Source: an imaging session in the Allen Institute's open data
# Standing calcium levels in inhibitory cells of visual cortex: set by the picture, slowest near the surface, lowered at each drink

A picture flashed for a quarter of a second might produce a brief pulse in the inhibitory neurons of visual cortex. In this mouse the pulse was the smaller part of their calcium signal. Each repeating picture moved the cells to a standing level, which held through the blank gaps and differed between pictures about three times as much as it varied within a flash cycle. One picture of eight gave the highest level in most cells. Cells near the surface took several seconds to reach their level, and deeper cells about one. Whenever the mouse stopped to drink a reward, nearly the whole population fell together. The deep cells came back as soon as running resumed, while the upper cell bodies climbed slowly. Estimated firing moved much faster, so these levels probably average over recent firing.

## The cells and the task

Inhibitory neurons form several families. Parvalbumin (PV) cells inhibit the bodies of excitatory neurons, and somatostatin (SST) cells inhibit their dendrites. VIP cells mainly inhibit other inhibitory cells, especially SST cells. Layer 1, just under the surface, holds neurogliaform cells and their relatives, which deliver prolonged inhibition to dendritic tips and are themselves restrained by SST cells (Abs et al., 2018, Neuron).

In this four-month-old female mouse, the calcium indicator jGCaMP8s was targeted to all of these families at once. Their identities are therefore unknown, and every assignment below is a guess. Eight planes of primary visual cortex, each 400 µm wide, were imaged about 11 times a second. They held 429 cell bodies, after removing likely duplicates and cells at the image edge. There were 105 top cells (36–82 µm deep, roughly layer 1), 158 middle cells (110–182 µm) and 166 deep cells (248–288 µm, lower layer 2/3). Activity is given as percent change in fluorescence (ΔF/F), and differences in it as points.

The mouse was well trained in change detection. One of eight natural pictures, here called A to H, flashed for 250 ms every 750 ms, and a lick after the picture changed earned water. Five minutes of grey screen came before and after the hour-long task, followed by ten showings of a 30-second film.

For 47 minutes the mouse caught 173 of 211 changes and licked at only 2 of 29 sham changes, although early licks cut short nearly half of all trials. It ran almost constantly, braking at each flash and halting to drink. Then it largely gave up, catching 9 of the last 51 while still licking at other times. Task numbers refer to the working period unless stated otherwise.

## What the picture does

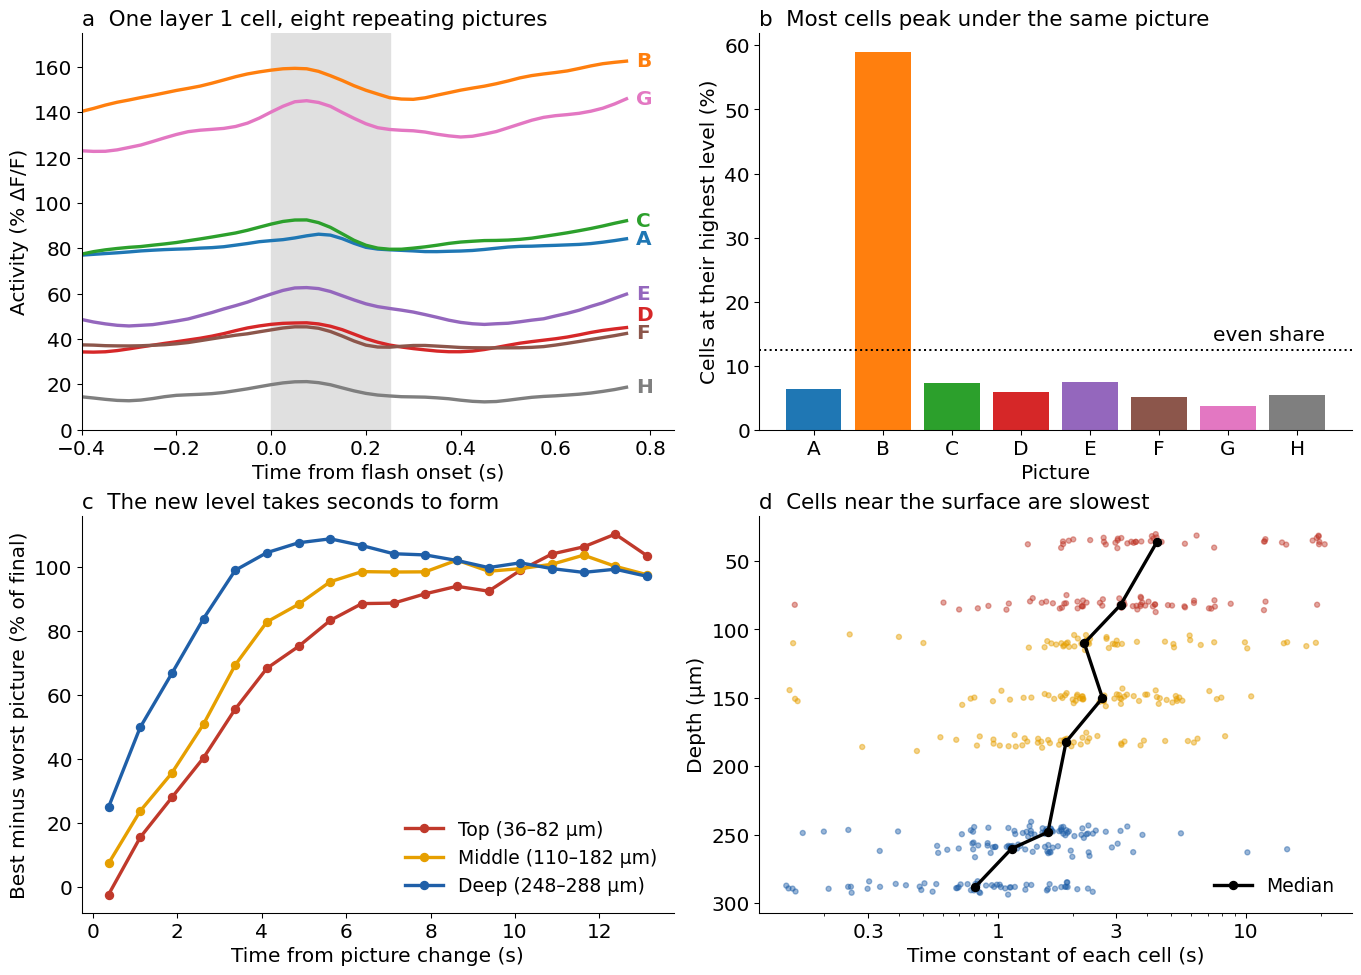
**1. Each picture sets a standing level.** In 418 of the 429 cells, activity averaged over the whole flash cycle depended on which picture was repeating. The layer 1 cell in panel a is an extreme case. It sat at 154% under picture B and 16% under picture H, and the flash itself (grey band) made only a ripple. In the median cell, the best and worst pictures differed by 28 points on held-out trials, against a ripple of 8 points under the best picture.

Picture identity accounted for 35% of the median cell's variation from one run of repeats to the next, against 3% with the picture labels shifted in time. Allowing for running speed, time in the session and time since reward hardly changed that share. Preferences were stable between the two halves of the working period (median correlation 0.84) and survived the mouse's giving up (0.80).

The simplest mechanism is that each flash adds or withholds a picture-specific amount of firing, and that the calcium outlasts the gap. In firing estimated from the calcium, the ripple was about as large as the difference between pictures. Half of the cells rose more for a changed picture than for its repeats, and the population's rise was about three times larger.

**2. One picture dominates, and it is not the one with the strongest onset.** Picture B gave the highest level in 253 cells, or 59%, where an even share would be 12.5% (panel b). No other picture won more than 8%. Mean activity was 32% under B and 14–22% under the other seven. The mouse ran no faster under B than under picture F, which gave half the activity. Bright cells favoured B as often as faint ones, and neighbours had hardly more similar preferences than cells 300 µm apart, so the bias extended across the imaged patch.

B also gave the highest level in the neuropil, the mesh of inhibitory axons and dendrites between the cell bodies. Yet in the first 150 ms of a flash, B raised it least of all eight. The pattern across cells under B also came closest to that under plain grey, though narrowly (correlations of 0.59 and 0.57 with the two grey periods, against 0.11–0.51 for other pictures).

My guess is that B puts little contrast on this patch of cortex and so spares cells that stronger pictures suppress. VIP cells are known to prefer low contrast and to be suppressed by high contrast (Millman et al., 2020, eLife). That cannot be the whole explanation, because 55% of the cells that flashes excite also peaked under B. Neither the pictures nor the pupil could be inspected, so an effect of B on arousal remains possible. Weak responses in these cells did not explain the mouse's errors. It caught only 30% of changes to G and 63% of changes to B, against 89–100% for the rest, although changes to G evoked one of the largest responses.

**3. The level forms more slowly toward the surface.** After a change, the difference between best and worst pictures reached half its final size in 1.1 s in deep cells, 2.6 s in middle cells and 3.1 s in top cells (panel c). These times include the pause to drink. After unrewarded changes they shortened to about 0.7 s in deep cells and 1.8 s in top cells. The median time constant of single cells fell from 4.4 s at 36 µm to 0.8 s at 288 µm (panel d). The gradient remained after the mouse gave up, when rewards were rare: 3.7 s in top cells and 1.5 s in deep cells.

During the first flash cycle, the calcium of top cells identified the new picture on only 42% of held-out trials, while the somewhat larger deep group reached 78%. Five seconds later the old picture could still be read on 36–44% of trials, against 14% by chance, about equally at all depths. But top cells register a change promptly. Their estimated firing identified the new picture on about 70% of trials within 0.35 s, before the mouse licked at about 0.5 s.

Much of the slowness is therefore probably calcium and not firing. Neuropil followed the picture faster than cell bodies did, with time constants of 1.6 s at the top and 0.7 s in the deep planes. Estimated firing was faster still, at 0.8 and 0.35 s. However, the order by depth held in all three measures. Top cells could also fall quickly, completing half of their drop within 0.7 s of a rewarded change. Slow calcium clearance may combine with a gradual rise in firing in the cell types near the surface.

## Two roles within each flash cycle

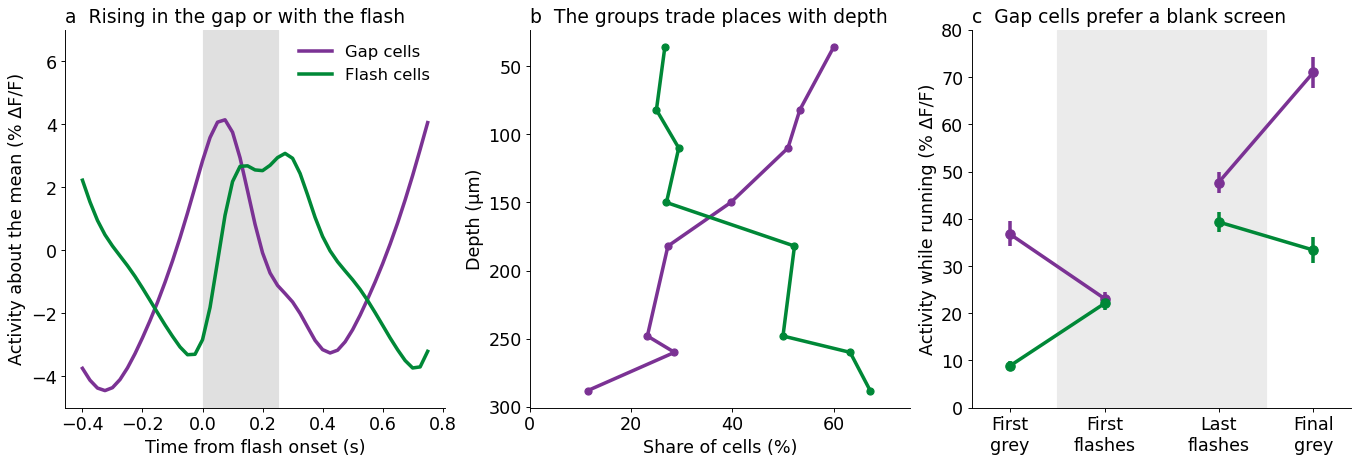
**4. Upper cells tend to rise in the gaps, and deep cells with the flash.** In 156 gap cells (36%), activity began to climb about 0.3 s before each flash and turned down about 75 ms after the picture appeared (panel a). Another 182 flash cells (42%) had no such climb and rose once the picture was on. The groups, two ends of a continuum, traded places with depth (panel b). Gap cells made up 60% of cells at 36 µm and 11% at 288 µm, while flash cells went from 27% to 67%. Each cell's climb was highly repeatable (correlation 0.94 between halves).

The mouse sped up in most gaps, by about 9 cm/s, but the climb followed its legs only in part. The climb measured 4.5 points overall, 4.2 in the cycles with the steadiest running and 2.7 when the mouse happened to be slowing. At rest it shrank to 1.5, but flash responses shrank by a similar factor. The neuropil around gap cells did not climb.

VIP cells are known to ramp up between familiar pictures in this task (Garrett et al., 2020, eLife), and many gap cells are probably VIP cells. Their abundance at 36 µm suggests that other layer 1 types join in. Flash cells are more plausibly PV and SST cells.

The climb need not be anticipation. It continued at 3.9 points when the mouse ran after giving up. Moreover, 69% of gap cells were more active on a blank screen than during flashes at both ends of the task, compared with 19% of flash cells (panel c), though drinking pauses widen the early difference. Gap cells may just be escaping toward their blank-screen level until the next picture knocks them down. No flashes were omitted or mistimed, so the two readings cannot be separated.

Gap cells were somewhat more active before caught changes than before missed ones (31% against 24%). The link survived allowance for pictures, speed and timing (correlation 0.21, p = 0.002). It rests on 38 misses, was not significant within the two hard pictures, and is only a hint that gap cells reflect readiness.

## What the mouse's behaviour does

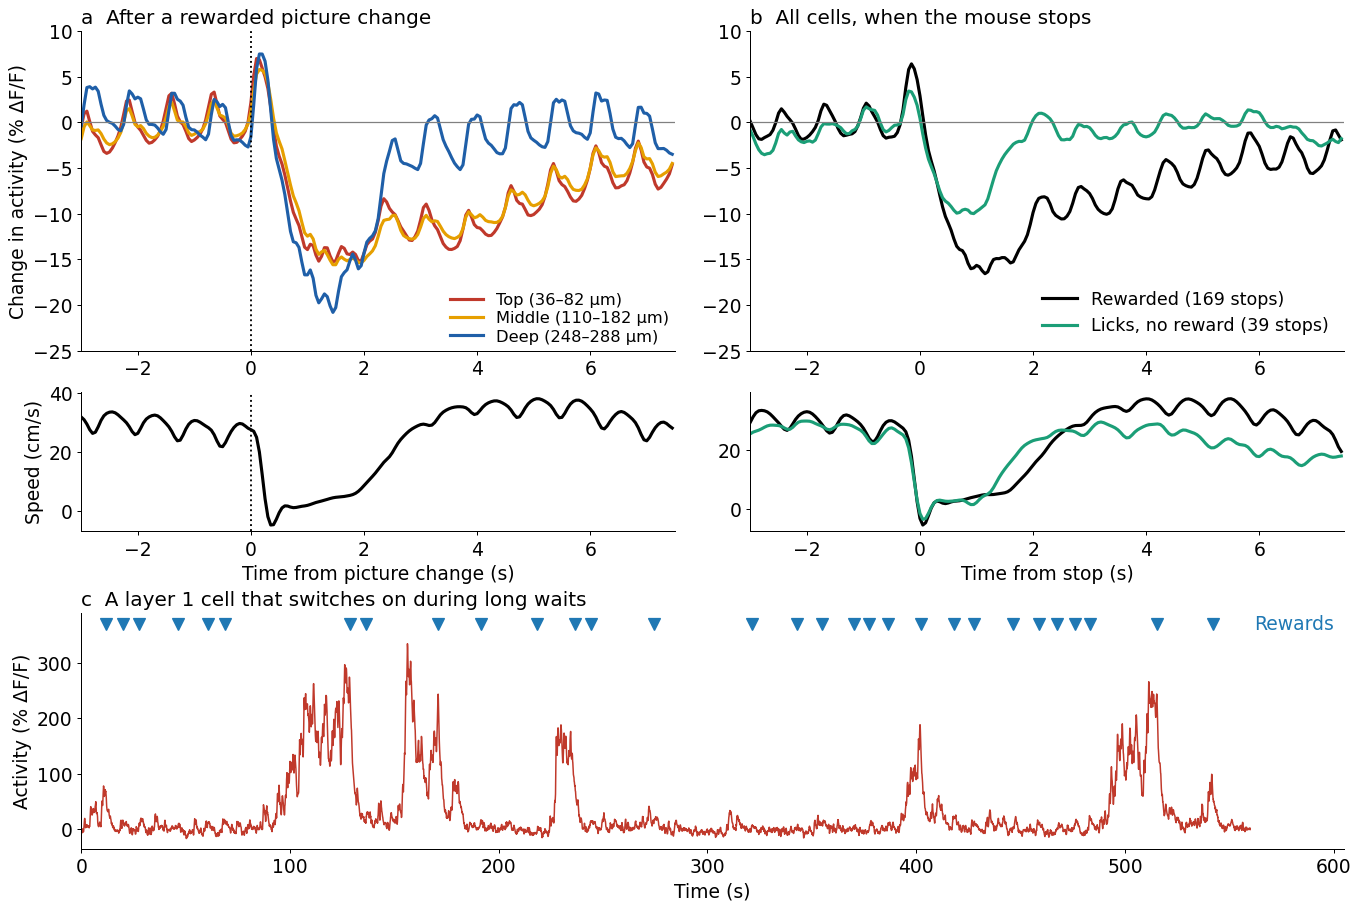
**5. Stopping to drink lowers nearly every cell, and upper gap cells stay down.** One to two seconds after a caught change, 373 cells (87%) were below their earlier level and only 17 were above it. Mean activity fell from 21% to 5%. The tissue moved at these halts, but the fall was as large when it moved least. Nor was the change of picture alone responsible. For the two hard pictures, B and G, caught changes lowered activity by 13 points and missed changes raised it by 4.

Recovery depended on depth (panel a). Deep cells were halfway back 2.3 s after the change, just when running speed was. Middle and top cells needed 5.2 and 5.5 s. At around 3.4 s, with the mouse back at full speed, deep cells retained only 12% of their drop and top cells 84%. This tail came from the upper gap cells, which needed almost 6 s, while flash cells at every depth needed about 2 s. It lay mainly in cell-body calcium. Layer 1 neuropil and the estimated firing of top cells were halfway back in about 2 s, and retained only a quarter of their drop at 3.4 s.

Stopping explains much of the initial fall, which began before the water arrived. When the mouse halted and licked without reward, the same cells fell (correlation across cells 0.89), by 10 points at the trough instead of 16, and recovered in about two seconds (panel b). Those halts were about a third shorter and began from lower activity, which accounted for about half of the difference in the tail. The rest may come from the water, the longer licking or the new picture.

Some cells kept rising. In 52 long waits after a reward, 27% of top cells and 8% of deep cells were higher at 12–16 s than at 5–7 s, although the mouse had slowed. Their calcium is thus a rough gauge of time since the last reward.

The fall is not what work on VIP cells predicts. During initial learning of an auditory task, reward activated most VIP cells across the cortex, including visual cortex (Szadai et al., 2022, eLife). For this practised, fast-running mouse, a reward was also a pause. My guess is that the loss of movement-related drive, perhaps cholinergic, outweighs any excitation from an expected reward.

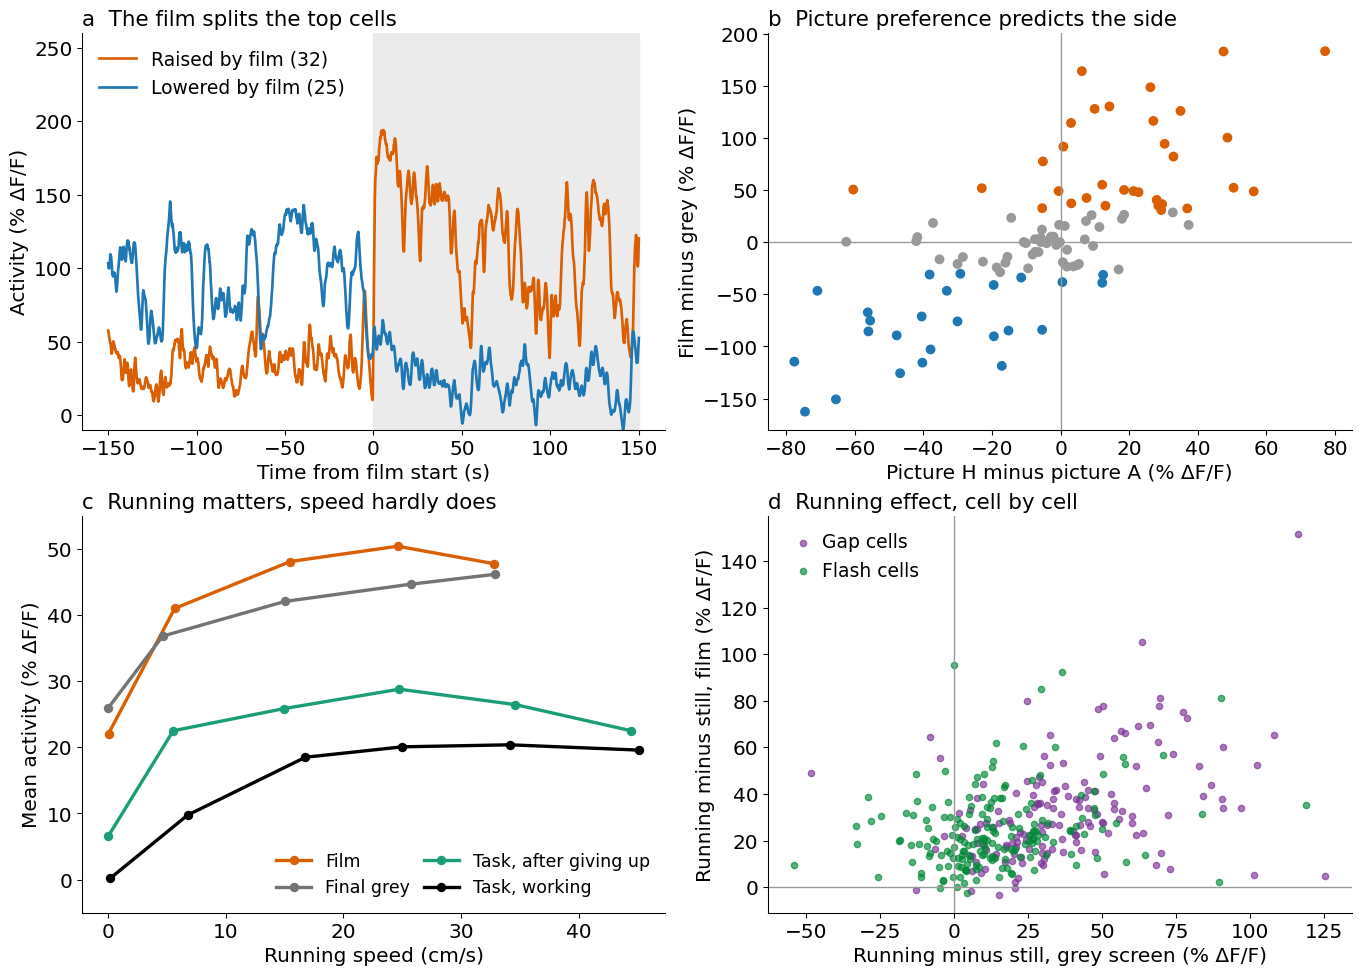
**6. A film pushes layer 1 cells in opposite directions.** When the film replaced the grey screen, an unchanged median hid large opposite shifts (panel a). Comparing running periods only, 32 of the 105 top cells rose by more than 30 points, on average from 56% to 135%. Another 25 fell by more than 30 points, from 112% to 34%. Top cells formed a continuum between these extremes, with a spread more than twice that of deep cells.

Each cell's direction was predictable from the task (panel b). Cells that preferred picture H to picture A rose with the film, and cells that preferred A fell (rank correlation 0.70 for this best of 28 pairs, unchanged when each cell was left out of choosing the pair). The split is therefore a lasting property of the cells and not a late drift in focus. Layer 1 apparently contains both cells recruited by rich visual input and cells shut down by it, so a film changes which cells supply inhibition. Inhibition between the two kinds, or unequal input from SST cells, could produce this.

**7. Running acts more like a switch than a speedometer.** Late in the task, when the mouse often rested, running raised 342 cells (80%) and lowered 3. The median gain was 22 points, and the middle half of cells gained 13–32. Half or more of the effect was present at a slow walk, and mean activity was nearly flat from 15 to 45 cm/s (panel c). That shape suggests a change of arousal state more than a measurement of speed.

What running did to each cell depended on the screen (panel d). On grey, with under a minute of running to go on, gap cells gained a median of 33 points and flash cells only 11. During the film the gains were closer, at 28 and 21. Ten cells, seven of them flash cells, were lowered by running on grey. None was significantly lowered during the film. This would fit if many flash cells are SST cells, which largely need visual input to follow running, whereas VIP and PV cells do so even in darkness (Pakan et al., 2016, eLife).

At matched speed, activity was higher after the mouse gave up, and much higher in the final grey period than in the first. But the tissue shifted at about the time the mouse quit, so this slow rise cannot safely be called biological.

## Cells apart from the crowd

**8. Almost no cell was indifferent, and a few stood out.** Only seven cells showed no picture preference, gap climb or flash response, and five of them followed the film, if weakly. Cells that never lit up would not have been detected, and faint cells can borrow signal from the neuropil, so true silence may be more common than this.

Two cells at 36 µm behaved like latches. One (panel c of the reward figure) idled near 4% for most of the task, but 20 times it climbed above 100% and stayed there for 2–31 s. These episodes began a median of 13 s after the last reward, mostly under three of the pictures. Sixteen of the 20 ended within two seconds of the next reward, a window that covered only a quarter of the time. Water was not required, since the cell also fell at missed changes and unrewarded halts. It was on for 6% of the working period, but for 85% and 29% of the two grey periods and 87% of the film. Neurogliaform cells can integrate input slowly and then fire persistently (Suzuki et al., 2014, Frontiers in Cellular Neuroscience). My guess is that these cells do something similar.

Another cell, small and 82 µm deep, sat near 4% during the task. It then burst to at least 300% in each of the ten showings of the film, nearly always at the moment the film started or looped. An inhibitory cell that looks almost idle for an hour may simply not have met its stimulus.

## What this adds up to

In this one session, the calcium of deeper inhibitory cells followed the present: the flash on the screen and whether the mouse was moving. That of upper cell bodies reflected the last several seconds: which picture had been repeating and how long ago the mouse had drunk. Neuropil and estimated firing suggest that inhibition itself moves faster, lifting in layer 1 mainly for the two seconds of each drinking pause. That could leave the dendritic tips of excitatory neurons more open to feedback just after a reward. Excitatory neurons were not recorded, and quieter VIP cells could have the opposite effect by releasing SST cells, so this last step remains a conjecture.

